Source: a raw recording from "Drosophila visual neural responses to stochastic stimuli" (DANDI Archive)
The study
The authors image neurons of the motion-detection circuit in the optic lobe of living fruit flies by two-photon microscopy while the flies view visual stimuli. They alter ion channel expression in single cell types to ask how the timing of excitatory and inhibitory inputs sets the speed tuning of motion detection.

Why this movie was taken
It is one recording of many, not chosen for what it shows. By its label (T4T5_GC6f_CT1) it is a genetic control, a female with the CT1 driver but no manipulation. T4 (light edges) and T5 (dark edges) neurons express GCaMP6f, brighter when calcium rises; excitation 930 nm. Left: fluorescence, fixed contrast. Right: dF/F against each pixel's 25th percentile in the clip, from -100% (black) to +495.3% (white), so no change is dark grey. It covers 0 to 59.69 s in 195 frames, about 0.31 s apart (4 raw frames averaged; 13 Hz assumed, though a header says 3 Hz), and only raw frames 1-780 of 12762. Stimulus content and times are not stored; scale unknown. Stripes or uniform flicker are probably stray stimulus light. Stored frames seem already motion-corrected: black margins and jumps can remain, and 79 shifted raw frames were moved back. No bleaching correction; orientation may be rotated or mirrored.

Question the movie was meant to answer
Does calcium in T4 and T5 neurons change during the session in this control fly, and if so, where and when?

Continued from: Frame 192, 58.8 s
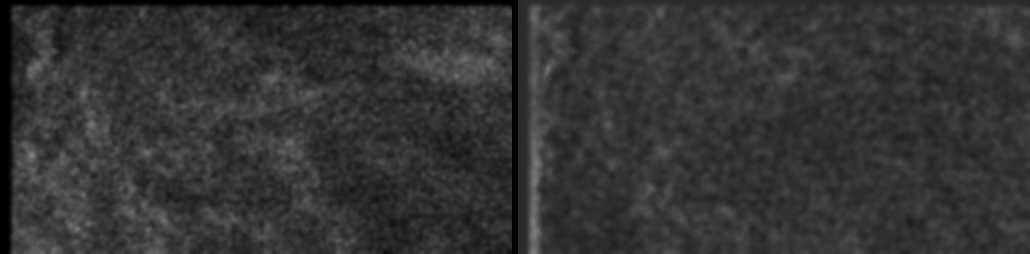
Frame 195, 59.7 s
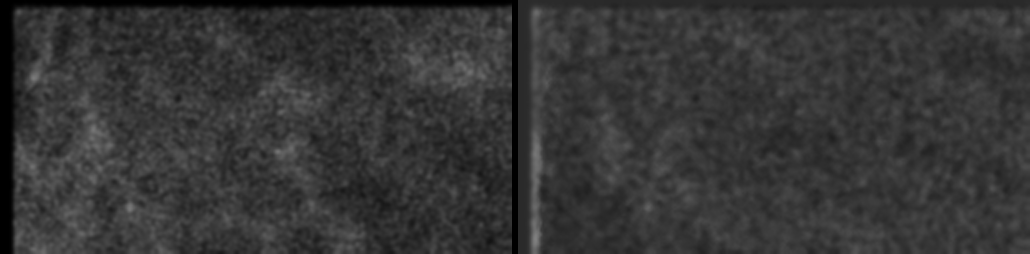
T4 and T5 neurons end the clip near resting calcium, with no new sweep in this last second. The mid-neuropil and far-edge patches stay visible in raw GCaMP6f and nearly flat in dF/F. A faint strand low in the neuropil at 59.1 s and a thin arc near the lower border at 59.4 s are close to noise. The even background is still rising, probably because the display is brightening, and at this stage of the first rise these neurons had not yet responded either.

Over the whole minute, strong calcium signals came as four bands that each crossed the neuropil in about 2 s, two from the top down and then two from the lower border up. Resting structures kept their places while the bands passed, so visual activity explains them better than brain movement. Stimulus times are missing and this is only about 6% of the recording, so tuning and the role of CT1 inhibition cannot be tested here.

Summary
T4 and T5 neurons report motion direction by combining fast excitation with delayed inhibition, part of it from CT1. Here they were mostly near resting calcium, but four bands of strong GCaMP6f signal crossed the neuropil, each in about 2 s: 11.4–13.8 s, 23.7–25.5 s, 33.2–35.7 s and 45.5–47.7 s. The first two ran from the top border down, the last two from the lower border up to the far edge. Each place brightened and faded within a few frames while resting patches and the edge strand largely kept their positions and form. This is best read as calcium passing through a retinotopic array of T4/T5 cells as an edge moved across the fly's view. The jumping empty margins follow the bright band and are probably image alignment chasing it, not the brain lurching.

The whole field also lightened and dimmed by a uniform amount, about every 12 s, without change in tissue contrast. This is probably stray light from a display that brightens and darkens. Other control flies show the same light cycle, and most show bright bands during it, including one with no shifted frames.

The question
Yes, calcium very probably changes. Mid-neuropil responds at 12.0–13.2, 24.0–25.2, 33.8–35.1 and 46.2–47.1 s, the far edge at 0.6, 11.4–12.0, 35.1–36.9 and 47.4–47.7 s, and neurites near the edge strand at 22.8–24.6, 33.2–34.2, 45.8 and weakly 56.9–58.2 s. The frames at 12.9, 24.6, 34.2 and 46.5 s are the best evidence, because resting landmarks and intense activity appear together. No response was tissue-wide or sustained; the slow even changes are not calcium. Light rises accompany the first and third bands and falls the second and fourth, so T4 and T5 respectively are likely, but stimulus records are missing. Small real movements blur some details, and only about 6% of the recording was seen.

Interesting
First, the later pair of bands ran in the opposite direction and, in mid-neuropil, lay farther from the edge strand than the first pair. Reversed edges may excite T4/T5 terminals in a different lobula plate layer, as motion in different directions does in other work (PMC5047565). Confidence is moderate for reversal and low to moderate for the layer. Logged stimulus direction with a layer marker would test it.

Second, the bands during light falls were weaker (peaks about +360%) than those during rises (about +430 to +480%). T5 may be less represented in this plane or respond less, or the dark edges may have lower contrast. Confidence is low with two of each; repeated trials of both edge types at several depths would separate these.

Third, the first two bands came late in the light change, the third early, and the fourth just before the main fall. Receptive fields near one side of the display would be reached late by an edge moving one way and early when it returns. I hold this with moderate confidence. Mapping receptive fields with small bars would test it. It also predicts that the light rise starting at about 57 s could bring another response after the clip ends.

